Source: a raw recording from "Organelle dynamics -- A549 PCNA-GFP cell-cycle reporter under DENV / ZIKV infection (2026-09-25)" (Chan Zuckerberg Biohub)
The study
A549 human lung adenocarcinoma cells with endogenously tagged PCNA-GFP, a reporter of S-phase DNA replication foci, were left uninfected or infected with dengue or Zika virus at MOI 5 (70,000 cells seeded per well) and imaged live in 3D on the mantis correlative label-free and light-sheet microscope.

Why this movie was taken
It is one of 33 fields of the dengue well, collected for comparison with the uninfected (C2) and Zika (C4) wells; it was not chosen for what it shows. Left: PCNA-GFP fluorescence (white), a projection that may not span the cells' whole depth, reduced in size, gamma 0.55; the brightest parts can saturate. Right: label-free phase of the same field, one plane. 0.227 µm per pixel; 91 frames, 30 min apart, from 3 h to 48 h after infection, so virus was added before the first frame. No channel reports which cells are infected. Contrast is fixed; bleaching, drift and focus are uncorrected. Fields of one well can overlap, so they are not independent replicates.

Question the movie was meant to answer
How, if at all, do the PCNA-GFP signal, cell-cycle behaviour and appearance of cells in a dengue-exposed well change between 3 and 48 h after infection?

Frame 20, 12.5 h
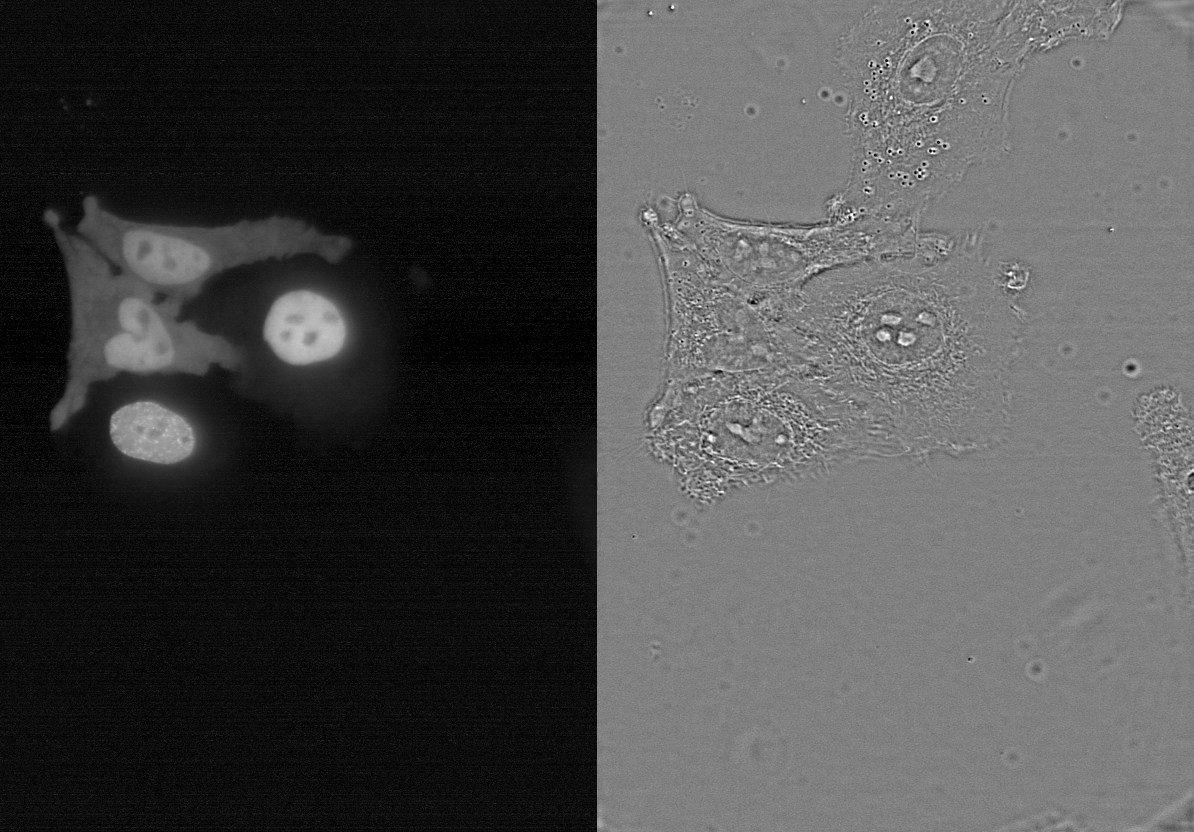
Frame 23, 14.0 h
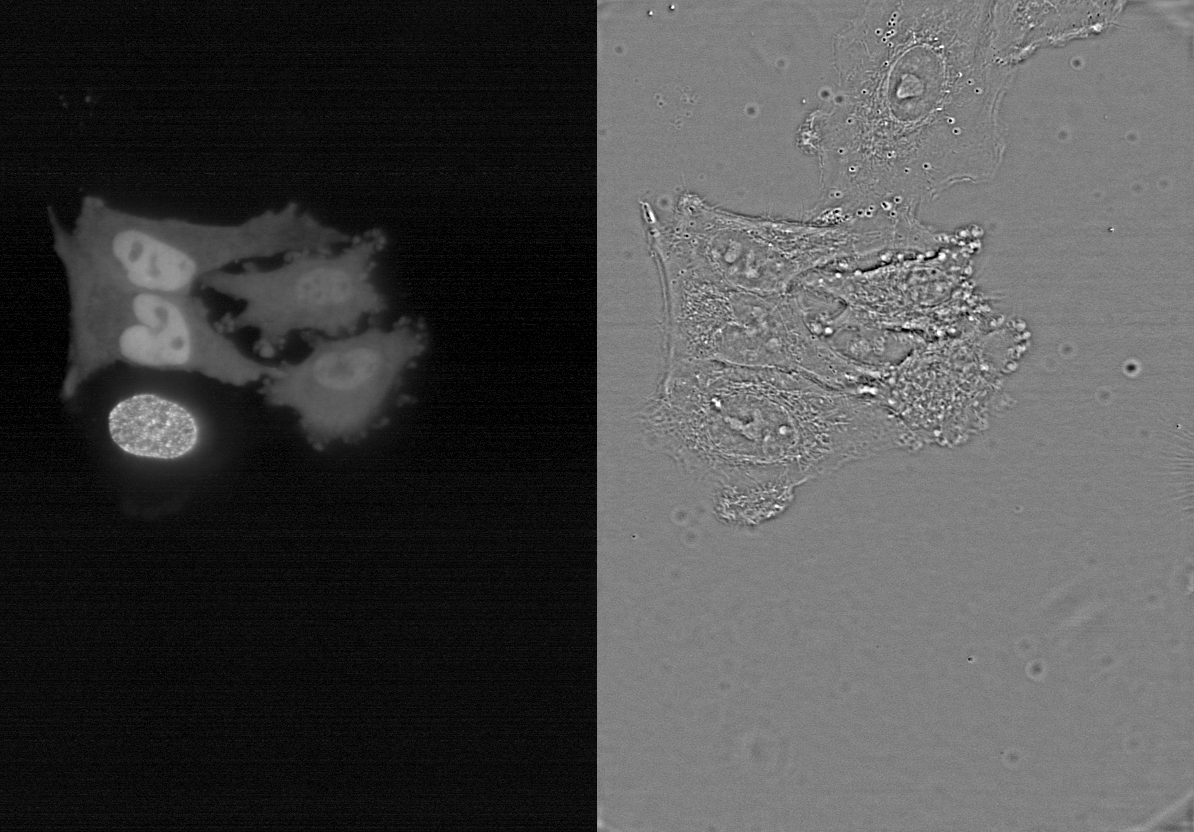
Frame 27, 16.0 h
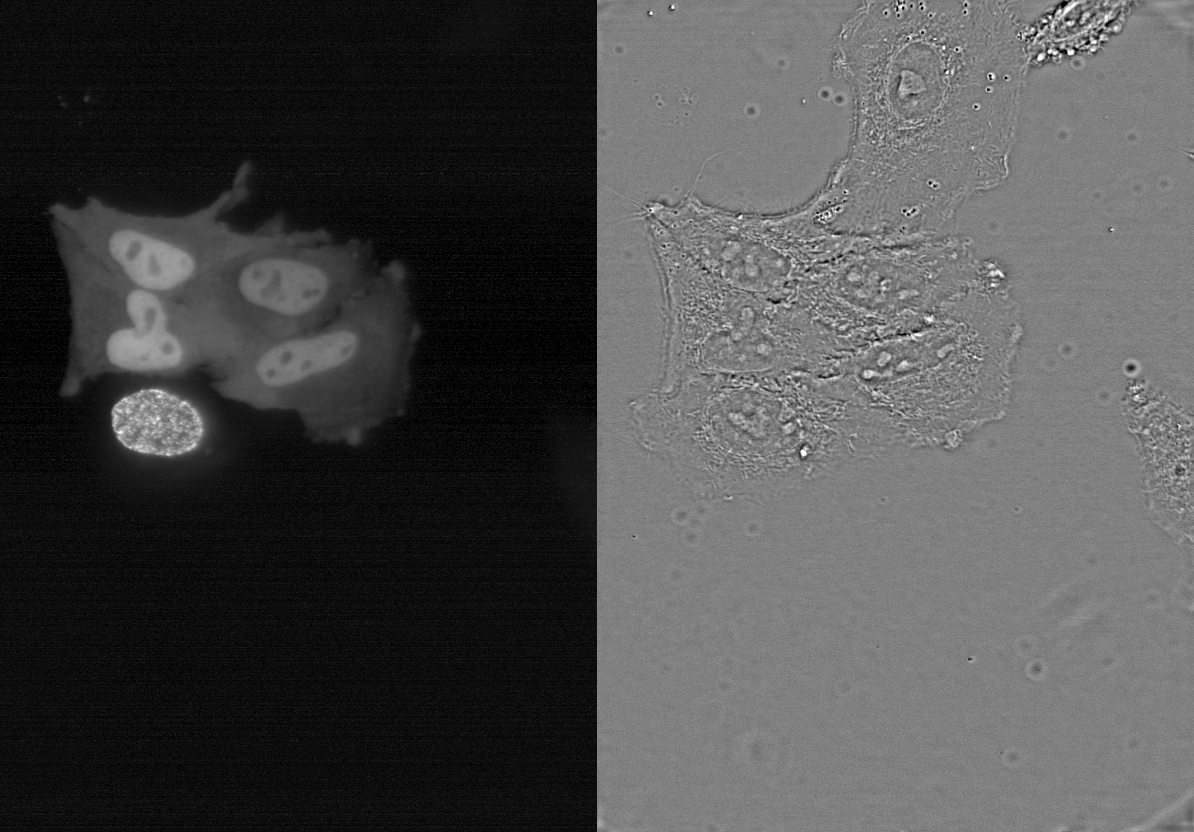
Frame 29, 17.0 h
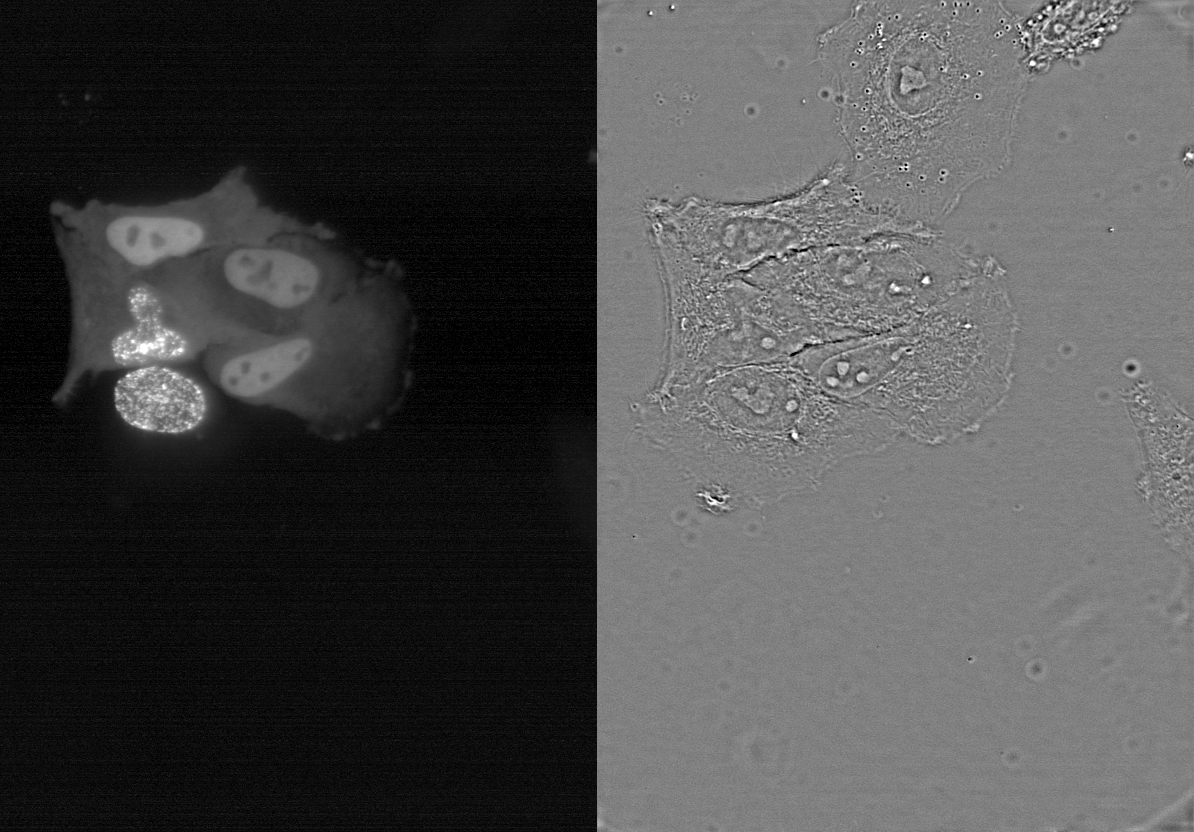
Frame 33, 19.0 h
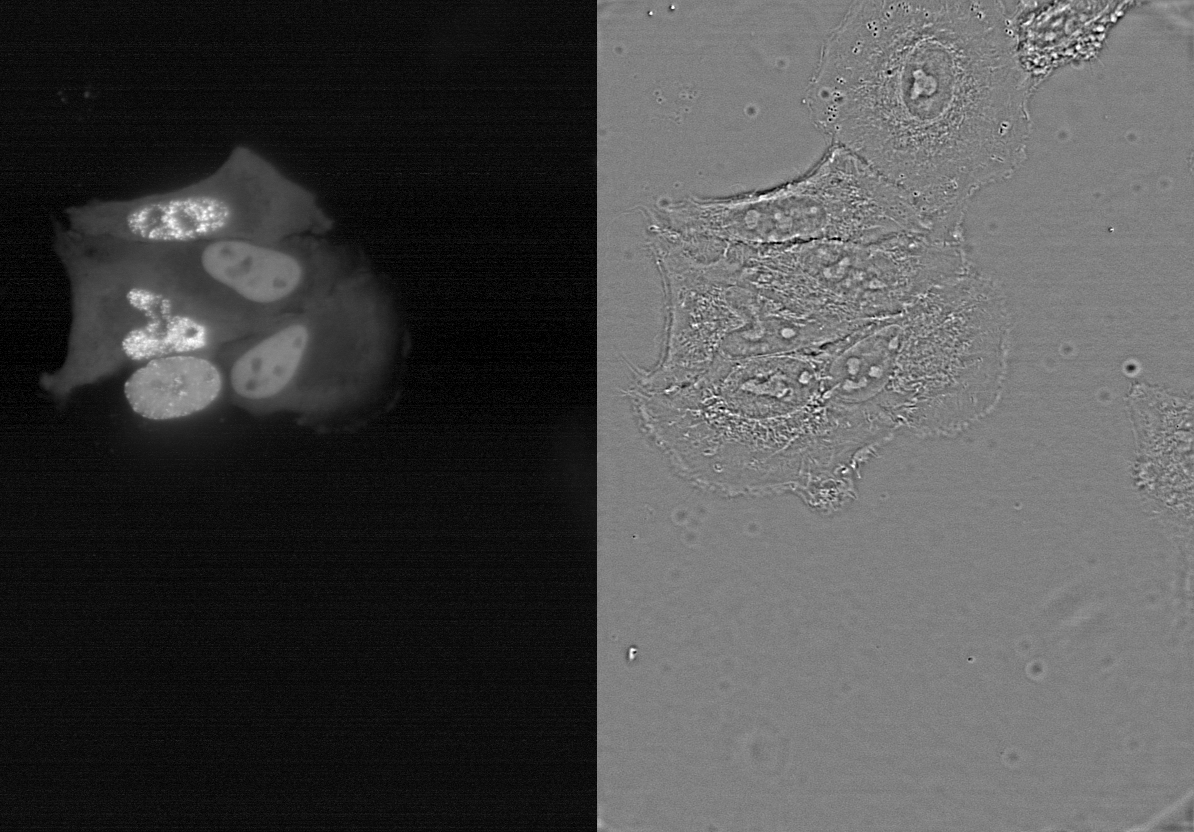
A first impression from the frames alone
PCNA foci repeatedly dissolve and reload within one S phase. Seen: the nucleus is packed with foci, turns mostly diffuse with sparse spots at 12.0-13.0 h, reloads by 14.0 h, turns diffuse again at 18.0-22.0 h, reloads by 23.5 h, then empties from about 25 h. Adjacent nuclei keep sharp foci during the dips, which argues against focus. Known: PCNA normally leaves chromatin as replication completes, and A549 cells carry wild-type p53. Inference: reversible checkpoint pausing, nucleotide shortage or repeated p53/p21 activity. The three losses start roughly 6-7 h apart, so a pulsatile stress signal is conceivable, but three events in one cell cannot establish a rhythm. Repair or re-replication could also give foci.

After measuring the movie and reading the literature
Replication spots vanish and return before cell death
In one cell of a dengue-exposed well, the bright dots that mark DNA copying vanished within half an hour and returned, twice, and then vanished a third time shortly before the cell died; none of about 15 cells followed through DNA copying in three uninfected fields did this.

First the limits. This is one nucleus. Nothing here reports DNA synthesis, damage or infection, so stalled replication is inferred and dengue as its cause is untested.

PCNA forms bright foci where DNA is copied; in undisturbed cells they evolve through S phase and vanish once. In this dengue-exposed field one nucleus enters S phase at 4.5 h. At 12.0 h its foci mostly dissolve within one frame into an even glow with sparse spots. They return at 14.0 h, strengthen until 17.5 h, dissolve again at 18.0 h, stay nearly absent until about 22 h, return over 22.5-23.5 h, and go at 25.0-25.5 h. The focus index falls by about 40-60% at each loss.

A focus artefact is unlikely: at the 18.0 h loss and the 14.0 h return the bright tail and the dim nucleoplasm move in opposite directions, phase sharpness is steady, and residual spots stay crisp. A projection missing part of the nucleus cannot be formally excluded without the stack. The first reader's appeal to neighbours holds only for the second gap; during the first, no neighbour was in S phase.

In three uninfected fields, 0 of 15 S phases followed from start to end showed a gap. The index did dip in four crowded or overlapping control tracks, but foci stayed visible there; this judgement was by eye. A full cycle repeated in 0 of 5 other movies. One dengue nucleus dimmed, partly recovered and died, and one Zika nucleus lost its foci 1.5 h before dying.

Was 18.0 h simply the end of S phase? Ten of ten control exits examined frame by frame pass through coarse clumped foci and then go blank; the target lost fine, dense foci and kept spots for hours. That favours interruption, though peak index alone does not separate the two, and re-replication or repair remains possible. Foci-on time sums to about 14 h, within the control range of 11.5-18.5 h. Across the first gap the focus pattern correlates at 0.55, above 0.37-0.41 for running S phase in the same nucleus, but control nuclei reach 0.54-0.61, so this is only weak support for return to the same sites.

The third loss coincides with retraction and is probably part of dying, which leaves no 6-7 h rhythm. p53/p21 pulses are disfavoured because p21 is kept low in S phase. Hydroxyurea is known to dissolve PCNA foci and washout to restore them (PMC11765805). What remains new is a drug-free, repeated, hours-long case in a virus-exposed well. Needed: the 3D stack, remaining fields scored blind, EdU, DNA content, RPA and viral antigen.

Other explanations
1) S phase ended by 18.0 h and the 22.5-25 h foci are re-replication or repair: about 15% for the second gap. For: focus index highest just before, 13.5 h after S onset. Against: 0 of 10 control exits lacked the coarse late-S stage that the target lacked; spots persist. Needs EdU and DNA content; not runnable here.
2) p53/p21 pulses: <10%. For: 6-7 h spacing; A549 wild-type p53 (established knowledge). Against: unequal gaps, third loss merges with death; PMC7349641 reports p21 kept low in S phase and considers inhibition of replicative synthesis by endogenous p21 highly unlikely. No p53/p21 reporter.
3) Focus, projection or rotation: <5%. Projection cannot be excluded formally without the 3D stack, but would have to hide foci across the whole nucleus while residual spots, nucleoli and phase stay sharp.
4) Ordinary S progression: <5%; 0 of 15 control S phases.
5) Pre-death replication shut-down: about 70% for the third loss (retraction from 24.0 h; similar Zika nucleus); does not explain the returns.
6) Phototoxicity or local stress independent of virus: open as the upstream cause; 15 gap-free control S phases under the same imaging argue against it being common.

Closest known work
Nearest, opened by passages: PMC11765805. HeLa, PC3 and DU145 with tagged PCNA/RPA1; hydroxyurea dissolves most PCNA foci (half-time about 2 min, some PCNA left at forks) and washout restores them in the same cell. Same: loss, residual spots and return within one S phase. Left as new: no drug, hours-long, twice in one S phase, in a virus-exposed well, followed by death.
PMC7349641 (opened by passages): p21 review, argues against the p21 mechanism.
PMC10673849 (opened by passages): p53/p21 dynamics after damage; passages returned do not address PCNA foci.
PMC9093132 (opened by passages): Zika-infected neural progenitors accumulate DNA damage without Chk1/Chk2 activation; no PCNA interruption in the passages read.
PMC5464964 (opened, no match for S-arrest terms): endogenous PCNA reporter.
PMC9937006 (abstract only): coronavirus proteins bind DNA polymerase delta, S-phase arrest in populations.
PMC6914801 (abstract only): ATAD5 removes PCNA from stalled forks for restart.

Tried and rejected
Automatic gap search over tracks in six movies flagged control nuclei too. In 4 control tracks of field 0092 the index fell to 0.08-0.11 during S phase (tracks 8, 11, 13, 15); in the crops these are overlapping or crowded nuclei whose foci remain visible with lower contrast, and track 8 also swaps to a sister. So the index alone is not specific; the zero count rests on inspection by eye, unblinded. Main-movie folded nucleus: slight dip at frames 58-59 (0.12->0.09->0.11), top nucleus: drop at frame 38 without clear return; neither counted. Automatic masks after 16.5 h split the target, so fixed disks were used. A wrong Zika crop was redone. Rhythm not supported. Could not be run: 3D stack, remaining fields, EdU, DNA content, viral antigen; same-place test across the second gap (masks unreliable).

